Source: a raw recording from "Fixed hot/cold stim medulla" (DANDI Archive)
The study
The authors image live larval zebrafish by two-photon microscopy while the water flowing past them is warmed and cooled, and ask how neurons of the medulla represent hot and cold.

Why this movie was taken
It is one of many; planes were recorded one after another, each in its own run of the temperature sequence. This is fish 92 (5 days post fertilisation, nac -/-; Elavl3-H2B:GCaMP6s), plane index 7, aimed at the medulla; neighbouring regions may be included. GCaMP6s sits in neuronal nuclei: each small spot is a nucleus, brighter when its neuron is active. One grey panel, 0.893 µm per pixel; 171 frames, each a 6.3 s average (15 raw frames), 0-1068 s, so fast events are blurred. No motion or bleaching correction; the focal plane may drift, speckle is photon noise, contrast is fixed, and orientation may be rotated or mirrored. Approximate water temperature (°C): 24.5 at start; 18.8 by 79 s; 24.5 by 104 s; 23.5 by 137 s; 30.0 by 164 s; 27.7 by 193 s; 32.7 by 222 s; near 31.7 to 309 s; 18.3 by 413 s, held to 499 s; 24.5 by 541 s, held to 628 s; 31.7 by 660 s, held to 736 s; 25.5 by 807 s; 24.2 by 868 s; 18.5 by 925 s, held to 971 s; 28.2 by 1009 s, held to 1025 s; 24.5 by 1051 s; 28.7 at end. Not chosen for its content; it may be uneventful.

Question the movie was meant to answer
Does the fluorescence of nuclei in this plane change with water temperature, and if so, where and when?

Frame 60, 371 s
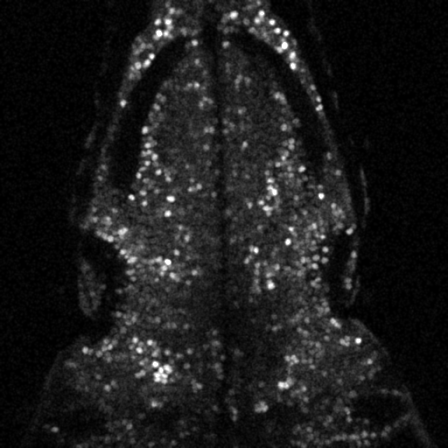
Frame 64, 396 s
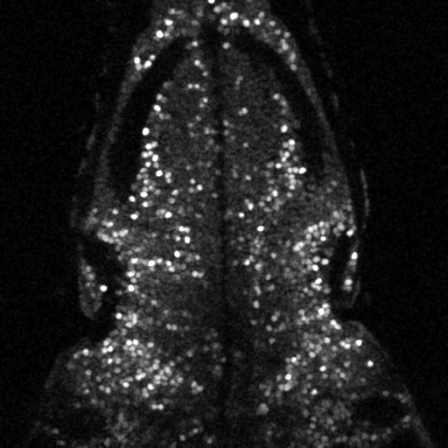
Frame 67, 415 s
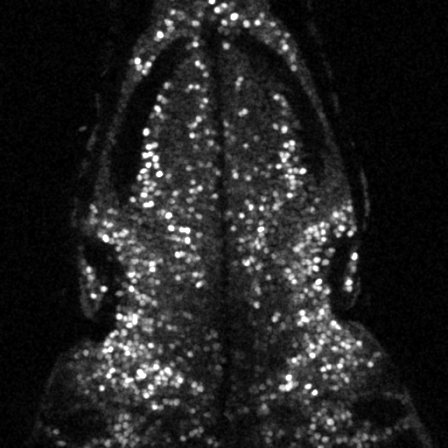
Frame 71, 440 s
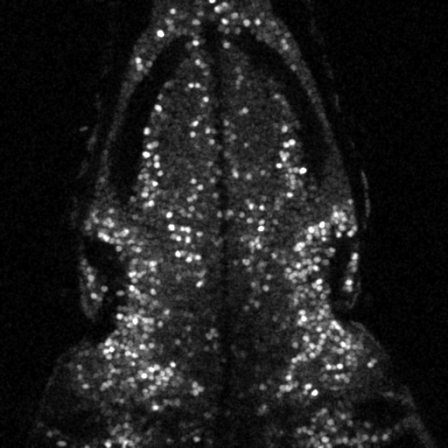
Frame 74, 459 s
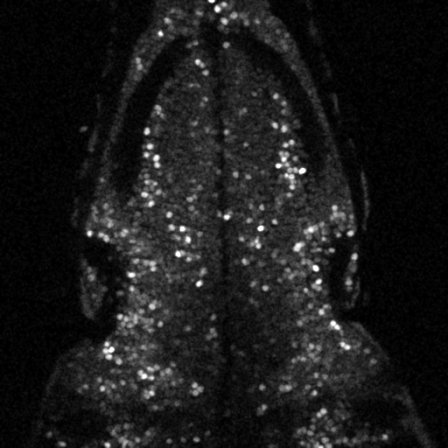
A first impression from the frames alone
Cooling recruits far more neurons when it starts from heat than from a neutral temperature. Frames: all three coolings end near 18-19 °C, but pocket borders and lobes are much more densely active in the second (396-440 s) than in the first (57-75 s) or third (917-942 s). Only the second falls without a pause from about 31 °C; the first starts at 24.5 °C and the third follows a long stay near 24-25 °C. Inference: these neurons may report cooling relative to a remembered temperature, with a memory that fades within about a minute at neutral temperature, or may sum the size of the fall. The fading during constant cold fits such a contrast signal. Alternatives are ramp rate, ramp length, and a depth shift after heat that brings more responsive cells into view.

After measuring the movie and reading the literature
Unbroken cooling from warmth excites hindbrain cells more
In one young zebrafish, 86 of 96 cold-responding cells in two side lobes of the imaged hindbrain plane were more active at the same cold water temperature when cooling ran without a pause from about 32 °C than when it started from about 24 °C, while cells near the midline showed little difference; the cause is untested.

First, what is missing. Each cooling was given once per run, in one order, without behaviour or volumetric depth control, so cause and mechanism are untested.

What is seen is solid in this movie. The fish was cooled three times to about 18-19 °C, and only the second cooling ran unbroken from about 32 °C. Choosing cells by their third response alone and comparing at 19.6 °C, the second cooling gives the largest response in 86 of 96 lobe cells and 85 of 111 pocket-border cells, but in only 25 of 62 medial cells. Beyond noise, 81 lobe cells prefer the second over the third and 3 the reverse. Mean lobe peaks are 2.4, 5.8 and 3.1. 'Recruits far more neurons' is too strong: active spots over the plane number 440, 590 and 511, and 89 of 503 cells prefer the third.

The medial cells, in the same frames, argue against a focus or direct temperature artefact, as does the match of silent tissue (0.89, against 0.93 within one hold). Depth itself was not measured. Averaging over 6.3 s treats all coolings alike, and lag would disfavour the fastest ramp, which is the second.

It repeats in three more planes of this fish and, more weakly, in fish 85 (168 of 294 cells); fish 62 does not show it (85 of 272), with a smaller, slower ramp. In plane 2, only 194 of 416 cells keep the preference in the later hold. The lobe pattern repeats in plane 5 (39 of 55 cells): one animal.

For the lobes of this plane, a fall measured against a leaky average of about 60 s, above 3 °C, fits best (R2 0.91) and predicts the held-out third cooling (2.41 predicted, 2.37 seen). Level and rate alone fail, and a steep rate threshold predicts about 0.9 there. But cell by cell it wins in only 59 of 135 lobe cells, and the same held-out test fails in the plane 2 box and in plane 15, where the first response is unexpectedly small. Fish 85 does not distinguish the models. So history dependence or unbroken fall size is favoured at about 60%; the one-minute memory itself is a fit, not a finding.

Adaptation to cold is known. The nearest opened paper, on mouse lamina I, found cooling responses set by end temperature and indifferent to baseline, with much faster ramps. What remains new is the dependence, in a grouped hindbrain population beside medial cells lacking it. No paper on this dataset was found. Equal ramps after varied holds, in random order, would decide it.

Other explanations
1. Ramp rate (c2 0.129, c1 0.114, c3 0.100 °C/s): about 17%. For: steep-threshold rate models reach train R2 0.74-0.78 in the lobes and give the best train fit (0.88) in the plane 2 box. Against: they predict a peak of 0.89-0.91 for the third cooling where 2.37 was seen, with held-out R2 below 0. Temperatures are approximate, so a brief faster stretch is not excluded.

2. Order, arousal or movement: about 15%. One cooling of each kind, fixed order, no behaviour recorded here. In plane 15 the first response is far below the third (1.63 vs 5.75), which the contrast model does not explain and an order, focus or excitability change might. Against a simple trend: the middle cooling is the largest.

3. Depth shift: about 5%. Depth was not measured. Against: silent-pixel anatomy matches c2-c3 at 0.89 (0.93 within c3), medial cells in the same frames barely differ, and four planes show the effect. For: position at the c2 peak differs by 0.6 px from c3 and 1.0 px from c1; the c1-c2 match is lower (0.81; 0.60 and 0.57 in planes 5 and 15); hot-cold match is 0.66. Non-rigid or volumetric correction could not be run.

4. Direct temperature effect on GCaMP: under 3%; temperature is matched and medial cells differ little.

5. Cold level with adaptation: good for medial cells (R2 0.80), poor for lobes (predicts 2.48/2.97/2.66).

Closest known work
Nearest opened: PMC8374708 (passages read), mouse lamina I projection neurons imaged with varied baselines and fixed end temperatures. Same: cooling cells adapt at constant cold. Different: size follows end temperature and does NOT depend on baseline, with far faster ramps (about 2 °C/s or more).

PMC10624821 (passages read): fly second-order thermosensory cells give ON responses that track rate, independent of absolute temperature; lateral-horn cells need above 0.2 °C/s. Different: rate, both directions.

PMC9358291 (passages read): fly cold nociceptors code rate plus steady cold, TRP inactivation about 3-20 s. Different: peripheral, shorter memory.

PMC9831669 (passages read): mouse dorsal horn cold-gain neurons; no history test in the passages read.

PMC10849091 (zebrafish preoptic area and temperature navigation): tried, not open; known only through its citation in PMC13121368. Ran 2016 on mouse spinal cooling is recalled only, not opened.

Left as new: the history or fall-size dependence at matched temperature in a spatially grouped fish hindbrain population, next to medial cells that lack it.

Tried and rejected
Whole-plane counts (weak contrast) replaced by regional, matched-temperature, per-cell counts. Selection on cooling 2 rejected as circular; selected on cooling 3 or 1. Level, rate, power of rate, thresholded rate, level-times-rate, within-cold adaptation and contrast compared on a held-out cooling.

Could averaging or excerpting produce it? 6.3 s averaging, slow indicator and fixed contrast treat all coolings alike; a lag would favour slower ramps, yet c2 is the fastest and largest; the early turn to warming can lower c1 but not c3, which was held cold. The whole recording is used, single plane, no projection. Display clipping would only shrink the c2 excess.

Not possible here: varied holds, random order, behaviour, volumetric depth matching. Not done: non-rigid motion correction; atlas registration, so lobes and pockets carry no anatomical names.

